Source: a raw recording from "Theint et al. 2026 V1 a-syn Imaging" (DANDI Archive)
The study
Lewy body dementias involve alpha-synuclein aggregates in cortical neurons and impaired visual perception. The authors inject primary visual cortex (V1) of Thy1-jRGECO1a mice with alpha-synuclein pre-formed fibrils, which seed aggregates, or a control solution, then image the awake mice through a cranial window over the following months.

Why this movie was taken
It is one of many recordings of spontaneous and visually evoked activity. Mouse 973, awake and head-fixed, views gratings 4 months after injection; which injection it got is not stated. Two-photon imaging of upper-layer V1. jRGECO1a brightens in neurons and their processes when they fire; it does not report aggregates. Left: fluorescence. Right: the same field as rise above each pixel's 30th percentile (dF/F, black 0%, white +66%), smoothed; faint flickering grain is photon noise. By protocol, gratings drift in one of 8 directions for 1 s, with 3 s of gray between; onsets and directions are not in the file. The clip is a 59.6 s excerpt, 150 frames about 0.4 s apart, each averaging 4 raw frames (10 Hz). Pixels 1.1 µm. Rigidly aligned; depth motion and bleaching uncorrected.

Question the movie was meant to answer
Which V1 neurons change activity while gratings are shown, when, and how strongly?

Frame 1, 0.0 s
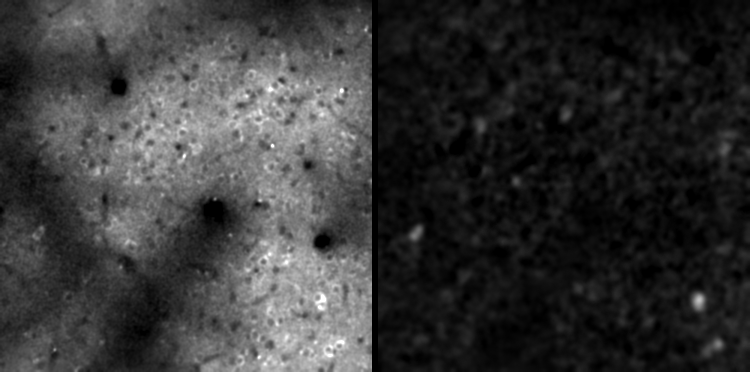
These are upper-layer neurons of mouse V1, mostly pyramidal cells given the Thy1 promoter, embedded in a felt of dendrites and axons that also carries jRGECO1a. Many somata appear as rings because the sensor fills the cytoplasm and is largely kept out of the nucleus; unlabelled cells and blood vessels leave gaps, the largest probably vessels diving through the cortex, and surface vessels probably cast the broader shadows. When a neuron spikes, calcium enters through voltage-gated channels and binds the sensor, which brightens within tens of milliseconds. In anaesthetised Thy1-jRGECO1a mice the signal halves within 0.1–0.2 s once firing stops [PMC6181368], so a cell that stays bright over several 0.4 s frames has probably kept spiking. In healthy mouse V1, thalamic and local inputs make each cell prefer certain drift directions, while inhibition keeps firing sparse. Gratings will probe which cells can be recruited, and whether that is altered if this animal received fibrils; the frame cannot tell us which injection it had.

At present the network is nearly quiet. One soma in the cell-rich patch beside a large vessel is clearly above its baseline, a few others are weakly raised, and the neuropil shows no shared rise. That fits scattered spontaneous firing or calcium decaying after earlier spikes, rather than a population response. Bright resting rings alone do not indicate firing, since expression level differs between cells.

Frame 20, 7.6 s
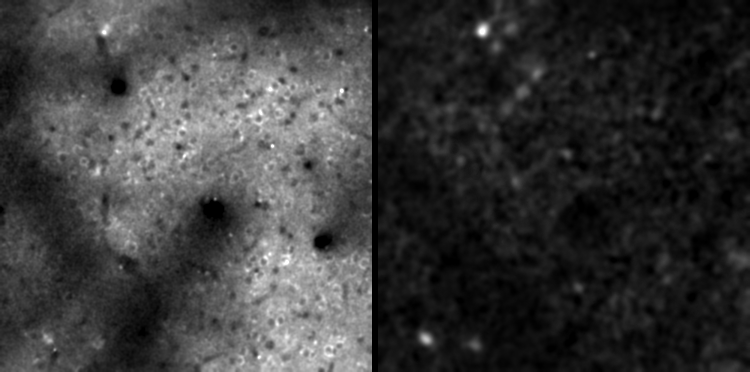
The network fires sparsely and in shifting sets, and its shared activity falters once. The soma that led at 0 s fades within about a second. At 2.8 s the field loses about 14% of its brightness in one 0.4 s step, neuropil included, and recovers over about a second. Small bright spots that do not follow activity, as expected of sensor stored in lysosomes [PMC4846379], keep their brightness. So light was not simply lost, and axons and dendrites probably paused together.

About a dozen scattered cells rise modestly near 4 s, then single somata dominate, one near the top of the patch at 4.8 s and one at the left edge of the cell-rich region from 6.0 to 6.8 s. The second climbs to nearly 60% above baseline and probably keeps spiking through that time. Its rises at 2.4 and 6.4 s lie 4 s apart, as the grating cycle would give, but it also rises at 3.6 s, so this is thin evidence. Neuropil also rises near 2 and 6 s.

A soma above the upper vessel and another far across the field are bright together at about 1 s, drop out, and are bright together again now. They may share input, but the far one also rises alone near 4.5 s, and two coincidences could be chance.

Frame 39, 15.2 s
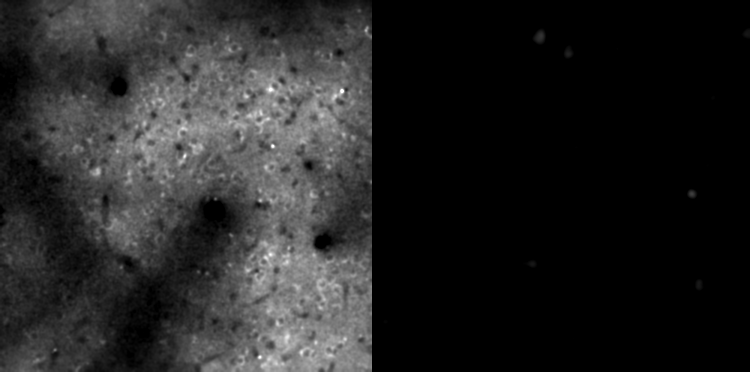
Sparse firing continues to pass between different cells, now with repeated field-wide swings. A soma in the cell-rich patch climbs from 8.8 s to the top of the range at 9.2 s and fades by 10 s, while another to its left takes over. The left-edge soma that fired at 6.4 s rises again at 10.0–10.4 s, joined by one right of the upper vessel, and both rise modestly at 14.4 s. That is a 4 s series, a first hint of grating drive. The earlier pair splits: the soma above the vessel is already dark at 8.8 s while its distant partner stays bright to 9.2 s, so they are not locked together, though part of their input may still be shared.

Neuropil falls well below baseline at 10.8–11.6 s, recovers, dips briefly at 12.8 s, rises broadly at 14 s with two bright somata, and falls to its lowest so far now. Static bright spots keep their brightness while the neuropil around them dims, so depth motion or absorption by blood can explain only a small part. A shared pause in the pooled axons and dendrites is more likely; in other work V1 neuropil fluctuates together over at least 200 µm [PMC5519560]. Dips at 2.8, 11.2 and 15.2 s fit multiples of 4 s, but none came near 7 s and the one at 12.8 s is off that rhythm.

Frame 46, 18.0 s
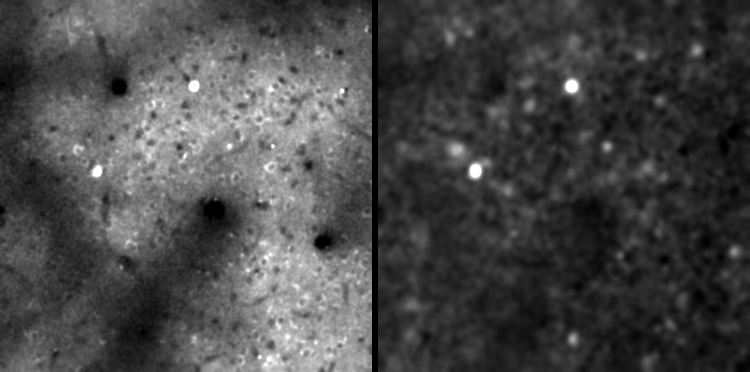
Two neurons now burst almost at once, against a broad neuropil rise. From 15.6 to 17.2 s small groups of other somata take brief, modest turns, and at 17.6 s the network is nearly quiet. By 18.0 s the soma right of the upper vessel and the one at the left edge of the cell-rich region reach the top of the dF/F range, and the left one's neighbour rises less. A step from near baseline within 0.4 s suggests several closely spaced spikes in each. The same two rose together at 10.4 and 14.4 s, so this is their third joint rise at about 4 s spacing, which points to shared drive and makes the gratings a good candidate.

Neuropil pools many dendrites and axons. The field brightens by about 12% in this single step while static bright spots do not, so most of the rise is probably calcium, from a grating volley or from arousal. The broad rises near 6, 14 and 18 s match multiples of 4 s. The bursting cells may be tuned to this direction, their earlier, weaker rises answering others. Without stimulus times, that remains a guess.

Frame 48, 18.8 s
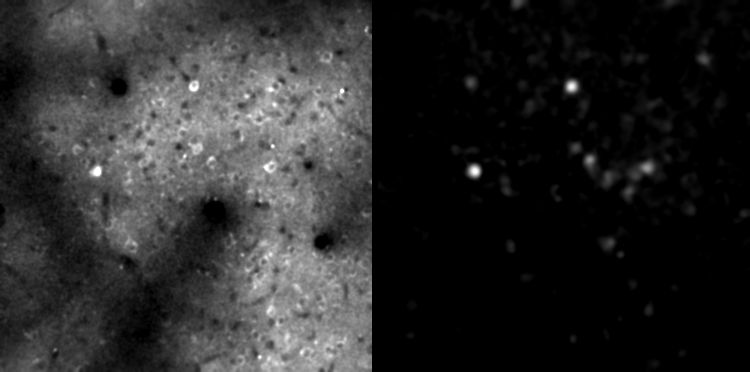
The two neurons that burst at 18.0 s have probably stopped firing strongly, and their calcium is now being cleared. Both stay at the top of the range through 18.4 s, then fade while remaining the brightest cells. With a sensor that clears by half in 0.1–0.2 s, that means spiking probably continued for about half a second or more. The left cell's upper neighbour fades first, while another soma just below and to its right peaks at 18.4 s and then drops. A small group above and to the right of the central vessel rises weakly at 18.4 s and persists, perhaps recruited slightly later.

Neuropil falls below baseline within 0.4 s, most deeply in the lower and left parts of the field. Static bright spots do not dim with it, so this is probably mostly a shared drop in calcium rather than a change of depth, and the late group's rise against it is likely to be real firing. Dips near 11, 15 and 19 s keep the roughly 4 s rhythm, each within about a second of a rise in the pair. Inhibition, or withdrawal of input after a visual response, could produce that order.

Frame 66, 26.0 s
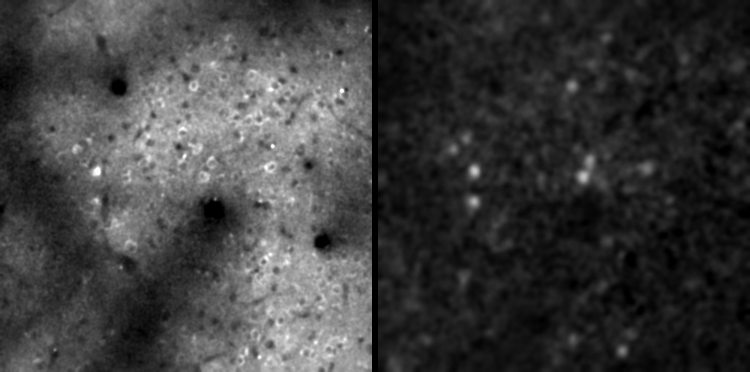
The pair that burst at 18.0 s is recruited again, strengthening the case for repeated shared drive. Both fade to near baseline by 21.2 s, apart from a modest rise of the left cell at 20.4–20.8 s, peak together at 22.0–22.4 s, drop out, and return at 26.0 s, the upper cell now more weakly. Their roughly 4 s spacing, kept since 10.4 s, matches the grating cycle. If directions vary, recurrence across cycles could mean broad tuning or drive shared across gratings, such as arousal, but stimulus times are needed.

Between those returns, other neurons take over: scattered cells at 23.2–23.6 s, then a diagonal trio above the central vessel and two cells at the left at 24.8 s. One of the trio nears the top of the range; it was weakly raised at 18.8 s, making real late recruitment then more plausible. By 26.0 s the trio has partly faded, while a soma just below it and one below the left burst cell are up, so activity passes between neighbours.

Neuropil is lowest at 19.2 s and stays mostly low until 21.2 s. It then rises with the pair at 22.0 s and again at 26.0 s, as expected if both receive the same volley.

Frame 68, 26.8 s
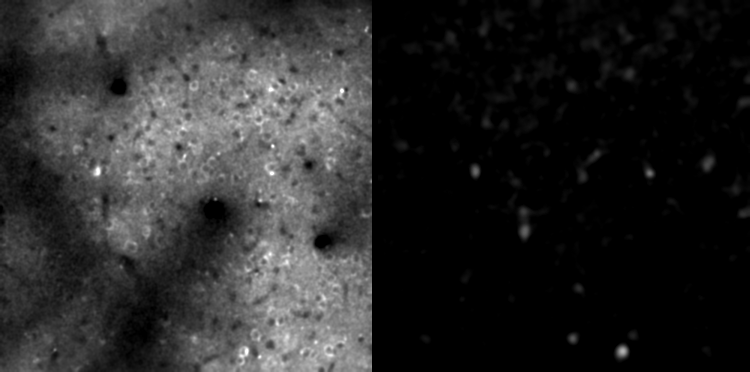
The 18.0 s pair peaks together again at 26.4 s: the left cell brightens slightly and the upper cell, only weak at 26.0 s, was still rising. A soma near the bottom of the field joins them, reaching almost the top of the range while a neighbour rises less. Meanwhile the two cells above the central vessel fade and the soma below the left burst cell drops almost to baseline, so the active set is still turning over cell by cell, consistent with brief bursts under partly shared drive.

By 26.8 s neuropil everywhere falls below baseline, most deeply in the lower left, and the upper cell nearly vanishes. The field loses about 10% in 0.4 s, which this sensor's clearance allows if firing in many processes stops together. Static bright spots do not dim, so a shift in depth is not needed. The elongated signal left of the central vessel and the thin streak above it may then be cells or processes still active. The bottom soma and left cell stay raised. This dip again follows the pair's peak within half a second, extending the roughly 4 s series, although no deep dip came near 23 s.

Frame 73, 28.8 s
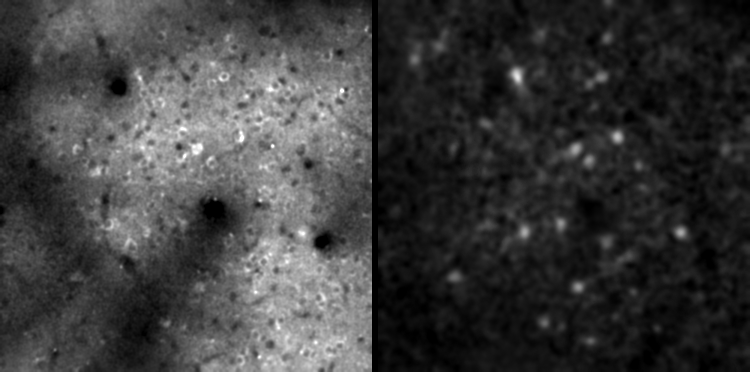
Firing passes between small groups as the last burst's calcium clears: the bottom soma and left burst cell are nearly gone by 27.2 s. A soma lying between the upper vessel and the upper burst cell flares then, drops out, and is brightest again at 28.8 s, with a tail that may be calcium in a proximal dendrite. Two somata and a weaker neighbour above the central vessel rise at 27.6 s; the main two stay faintly detectable to 28.4 s. By 28.8 s, three cells just above them take over, two of them probably from the 24.8 s trio, while about a dozen scattered cells rise modestly. The upper burst cell itself stays dark.

The signal left of the central vessel returns at the same spot as at 26.8 s, now compact and under high neuropil, so a real neuron is plausible.

Neuropil plunges again at 28.0 s, only 1.2 s after the last dip, then rises broadly by 28.8 s. Static bright spots keep their brightness, so this is probably a brief pause in shared activity. Coming off the 4 s series, it suggests that spontaneous swings of the network add to any that the gratings evoke.

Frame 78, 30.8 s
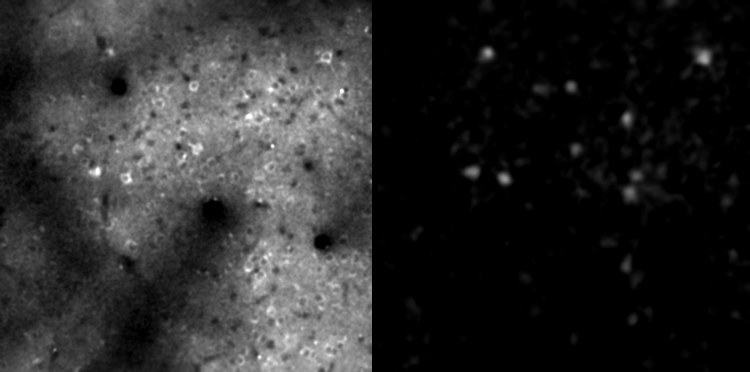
The two strongest neurons, right of the upper vessel and at the left edge of the cell-rich region, burst together again, the same pair as at 18.0 s. Both jump to the top of the range at 30.0 s, the left from near baseline, about 4 s after their last peak. Returns near 18, 22.4, 26.4 and 30 s favour grating-locked drive, though repeated arousal remains possible.

Before this, a soma beside the right-hand vessel peaks alone at 29.2 s and fades by 30.0 s, without a clear neuropil rise, as expected for an independent burst. An upper-right soma rises with the pair at 30.0 s. At 30.4 s, cells right of the central vessel join them, one above and one below.

Neuropil plunges at 30.8 s and the pair dims, as when firing stops and calcium clears. Against that fall a few other somata rise: the left cell's neighbour, one by the upper vessel, and one beside the upper-right soma of 30.0 s. Static bright spots are steady, so these are more likely late responders than cells newly in focus, although a slight depth change cannot be excluded for each. This dip follows that at 26.8 s by 4 s and the pair's burst by 0.8 s, as the dip at 18.8 s did.

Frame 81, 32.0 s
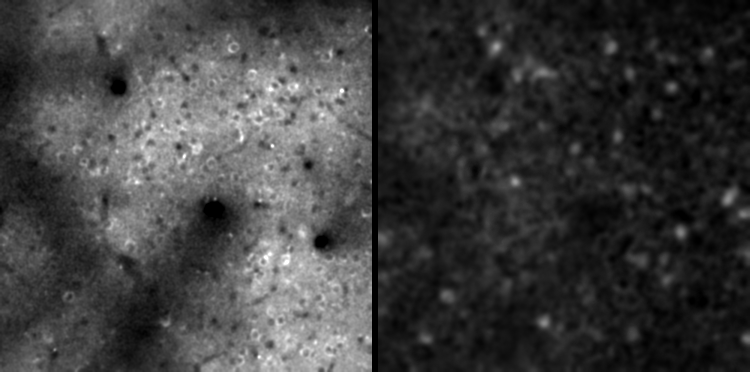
The burst group's calcium is clearing, and the whole network goes briefly quiet before a shared rebound. At 31.2 s neuropil falls as low as it did at 15.2 s and only about five somata stay faintly above baseline, including the left burst cell or one touching it and its neighbour; the upper burst cell is already dark. By 31.6 s nearly all have gone as neuropil recovers, so the late group of 30.8 s fired only briefly.

By 32.0 s neuropil is raised across the field, and several somata are modestly bright, such as two in the lower left and one near the top. Sideways shifts are under 1 µm throughout and static bright spots keep their brightness, so most of this rise is probably calcium, although a small depth change could help individual rings stand out. The pair does not take part. A spontaneous volley or a change of arousal could produce such a rise; in other work, running increases visual responses of V1 pyramidal cells [PMC5030095]. Coming only about 2 s after the last burst, it does not fit a simple 4 s grating rhythm.

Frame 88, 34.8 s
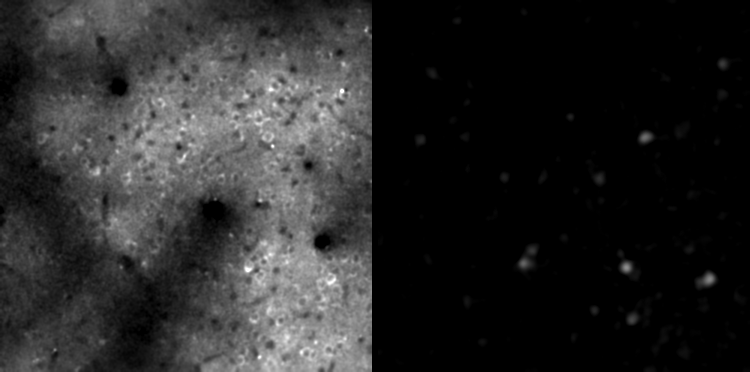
Activity passes to a new, widely spaced set of neurons. A soma just above the central vessel, the one that led the trio at 24.8 s, appears at 32.8 s and peaks at 33.2 s, alongside the soma beside the right-hand vessel that burst at 29.2 s; that cell thus returns after 4 s and the first after about 8 s. Both are still bright at 33.6 s and fall to about a third by 34.0 s, as fast as this sensor clears once firing stops. A soma below-right of the central vessel persists and a cell in the upper-right patch joins it through 34.4 s, as expected for sustained firing.

At 34.8 s neuropil drops below baseline everywhere. A cell farther right, up since 34.0 s, stays discernible, and two below-left of the central vessel appear, probably firing briefly since static bright spots hold their brightness. Dips at 26.8, 30.8 and 34.8 s strengthen the 4 s series, despite the extra one at 28.0 s. The 18.0 s pair returns only weakly near 34 s, by about 15%. So its response varies from cycle to cycle, as expected if the gratings differ in direction, yet the dip that follows is as deep as usual.

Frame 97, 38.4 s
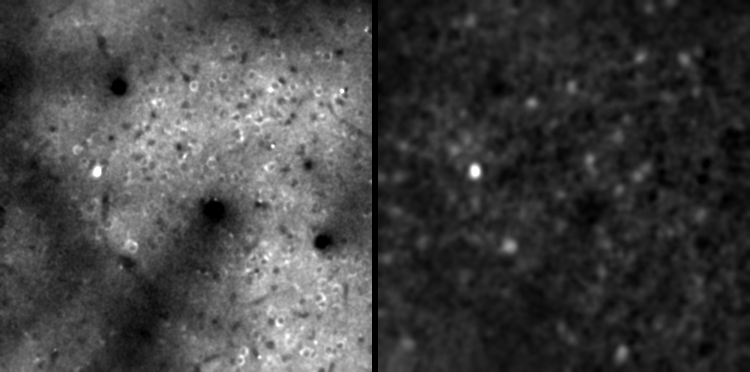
The left burst cell of the 18.0 s pair fires strongly again. It jumps from near baseline at 37.6 s to the top of the range by 38.0 s and holds it at 38.4 s, so several spikes probably continued for about half a second. That is about 8 s after its last strong burst and 4 s after its weak return near 34 s, keeping to a 4 s cycle. Its upper partner rises only modestly, by about 25%, so the two share a timetable but not response strength, as cells preferring different directions would.

Before this, activity crosses other groups. A chain of somata in the upper-right patch shows even in the neuropil trough at 35.2 s; two reach near the top at 36.0 s, then largely fade by 36.8 s, when a soma at the right edge flares. The soma above the central vessel builds from 36.4 s, peaks at 37.2 s and declines by 37.6 s, about 4 s after its 33.2 s burst, so it too may follow the cycle, leading the pair by about a second.

Neuropil rises broadly with the left cell at 38.0–38.4 s, probably pooling the same volley.

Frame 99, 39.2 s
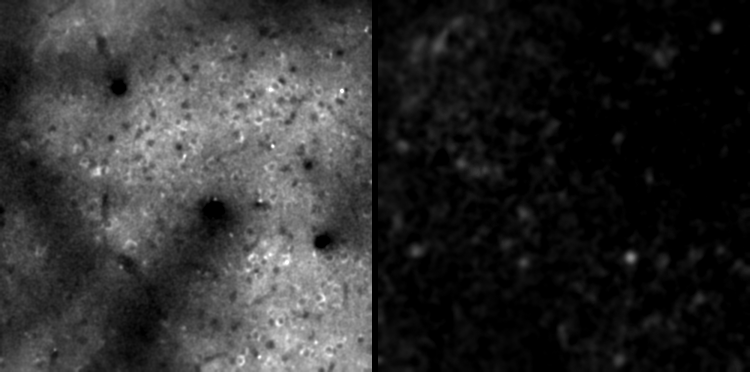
The left burst cell's burst was short, and the network settles back to its usual level. Its soma falls from the top of the range to a modest level by 38.8 s and lower still by 39.2 s, as expected for fast calcium clearance once spiking stops. Meanwhile a lower-right soma rises at 38.8 s, as if firing passed to another cell, but it too is lost by 39.2 s. One soma below-right of the central vessel then stands out modestly.

Neuropil falls from its high level at 38.4 s only to about its average, lowest in the upper right, so this is not a trough like those at 31.2 and 35.2 s. Deep troughs followed this cell's bursts near 18, 26.4 and 30 s within a second, and also its weak return near 34 s, but not this strong burst. The burst and the trough are therefore not tightly coupled, as expected if each depends in its own way on the grating or on the animal's state.

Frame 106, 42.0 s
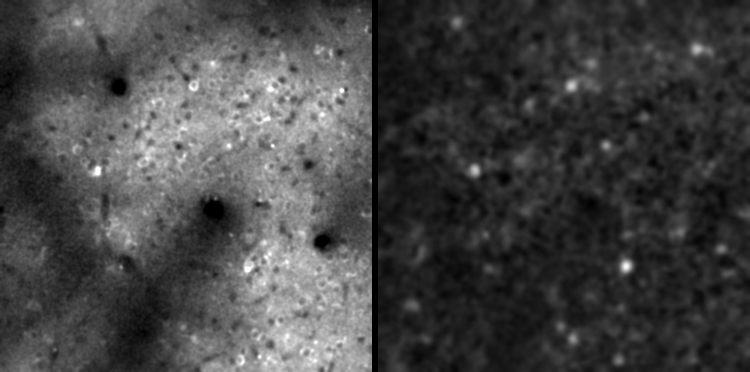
Firing passes from neurons above the central vessel to one beside the right-hand vessel, and the 18.0 s pair then returns. At 40.8 s, a cluster above the central vessel rises while neuropil is still low, after a shallow dip at 40.0 s. The 37.2 s soma is among them and peaks at 41.2 s, 4 s after its last burst; it has faded by 41.6 s.

The soma beside the right-hand vessel, active at 29.2 and 33.2 s, reaches near the top of the range at 41.2–41.6 s and falls by more than half by 42.0 s, as expected of this fast sensor. It again burst about a second ahead of the pair's turn in the cycle, as it did at 29.2 and 33.2 s, so these cells may be drawn in at another moment of the grating cycle.

The left burst cell is already raised at 41.6 s; by 42.0 s its upper partner joins it, both about 40% above baseline, along with a brighter soma below-right of the central vessel. The left cell's return, 4 s after its last burst began, supports grating-linked drive, and the accompanying neuropil rise fits a shared volley.

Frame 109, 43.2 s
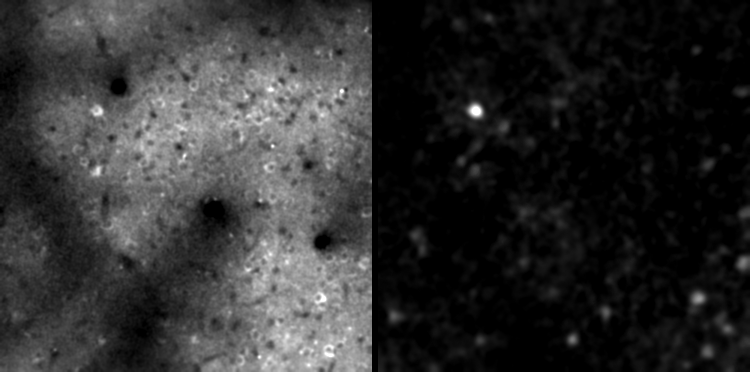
The network's lead passes from the 18.0 s pair to a soma just below the upper vessel. The left burst cell has lost half its signal by 42.4 s and lingers weakly, while its upper partner, the soma below-right of the central vessel and one in the upper-right patch stay raised. By 42.8 s the upper partner and the soma below-right of the vessel have faded too. The upper-right cell holds its level through 42.8 s and then largely fades by 43.2 s, as expected for firing of about a second.

The soma below the upper vessel jumps from near baseline at 42.4 s almost to the top of the range at 42.8 s and reaches it at 43.2 s, while neuropil falls. Several closely spaced spikes in this cell would do this. Static bright spots change by only a few percent, so refocusing is unlikely to account for it.

Neuropil falls only to about its average, so as after 38.4 s there is no deep trough. The sequence, pair first and another cell about a second later, resembles that after 18.0 and 30.0 s.

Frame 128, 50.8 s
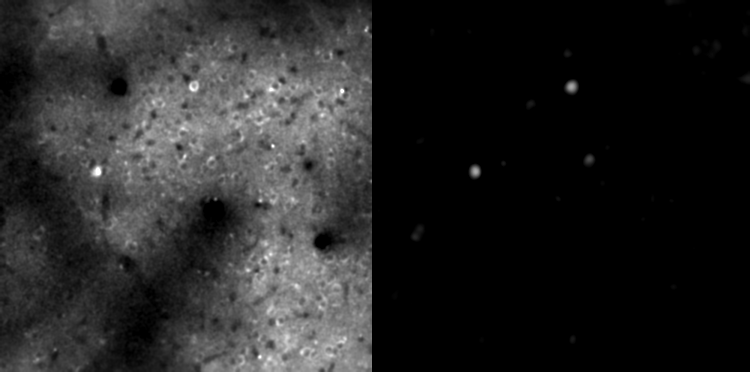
The pair that burst at 18.0 s fires strongly again, and its calcium is now clearing. Both cells jump from near baseline at 49.6 s to the top of the range at 50.0 s, together with a field-wide rise, and stay there at 50.4 s. By 50.8 s both have lost about half their signal as neuropil plunges below baseline. That is 8 s after their return at 42.0 s, two grating cycles; in the cycle between, near 46 s, only the left cell rose weakly. The pair again bursts with the network's shared volley, and a trough again follows within a second. A soma above-right of the central vessel rises more weakly with them and is still faintly up.

In between, firing moved across the field. A right-edge soma saturates at 44.0–44.4 s as several lower-right neighbours rise, suggesting local recruitment; the neighbours have largely faded by 45.6 s. A soma left of the left burst cell rises at 45.2 s and flares at 48.4 s with two somata above the central vessel, fading by 49.6 s.

Neuropil is low at 46.8–47.6 s, on the 4 s series of earlier troughs, but also at 49.6 s, so some pauses come at other times. Static bright spots stay steady throughout, which argues against movement as their main cause.

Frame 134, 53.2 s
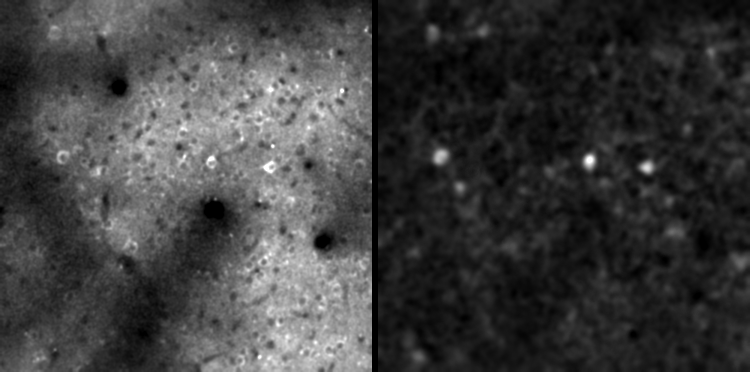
The network hands over from the 18.0 s pair to three widely spaced neurons, after a long pause. The pair dims by 51.2 s and is nearly gone by 51.6 s, as expected when spiking stops. Neuropil stays far below baseline from 50.8 to 51.6 s, and only a few cells show through it: a soma near the right edge is modestly raised from 51.2 to 52.0 s, and one left of the upper burst cell rises at 51.6 s.

The soma above the central vessel, weakly raised with the pair at 50.0–50.4 s, returns at 52.8 s and comes close to the top of the range at 53.2 s. A neighbour to its right and a cell left of the left burst cell, the one from 48.4 s, jump up at 53.2 s, suggesting closely spaced spikes in all three. The central soma's strong bursts, at 33.2, 37.2, 41.2 and now 53.2 s, fall on multiples of 4 s with two weak or missing turns, so it too probably follows the grating cycle; its small rise with the pair 3 s earlier is a separate response.

Neuropil dips at 52.4 s and rises from 52.8 s. Static bright spots do not follow these swings, so they probably reflect shared activity.

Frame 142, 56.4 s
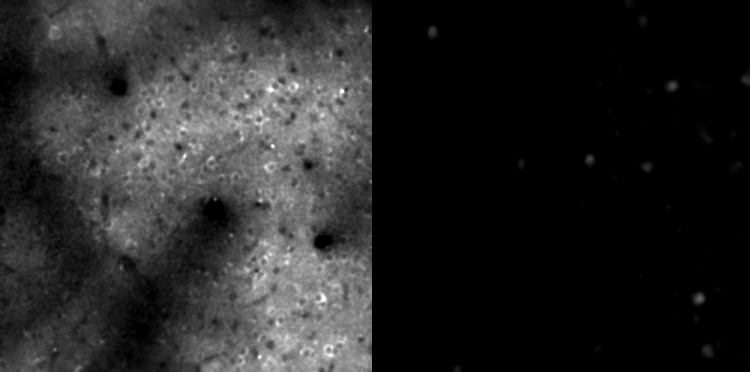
Firing moves to the right side and lower right, where neurons peak one after the other. A soma at the upper right edge flares at 54.8 s and again at 55.6 s. The soma nearest the bottom edge is weakly raised at 54.8 s, stays near the top of the range from 55.2 to 55.6 s and fades from 56.0 s. A soma above it, only modest at 55.2 s, nears the top at 56.0 s and is weakly up at 56.4 s. Local input may recruit them in sequence, or each may be driven separately.

The 18.0 s pair hardly responds on its usual turn near 54 s, though the soma below-right of the central vessel rises then. The three cells from 53.2 s are dimmer at 53.6 s, nearly lost at 54.4 s and back more weakly at 55.6–56.0 s. A ring-shaped soma near the upper-left edge follows much the same course, so these cells may share input.

At 56.4 s neuropil falls far below baseline everywhere, yet several of these somata remain discernible. The field loses about 12% in one step while static bright spots do not dim, so less collected light cannot explain it; a shared pause in activity is more likely. It comes off the 4 s series, so it is probably spontaneous or tied to the animal's state.

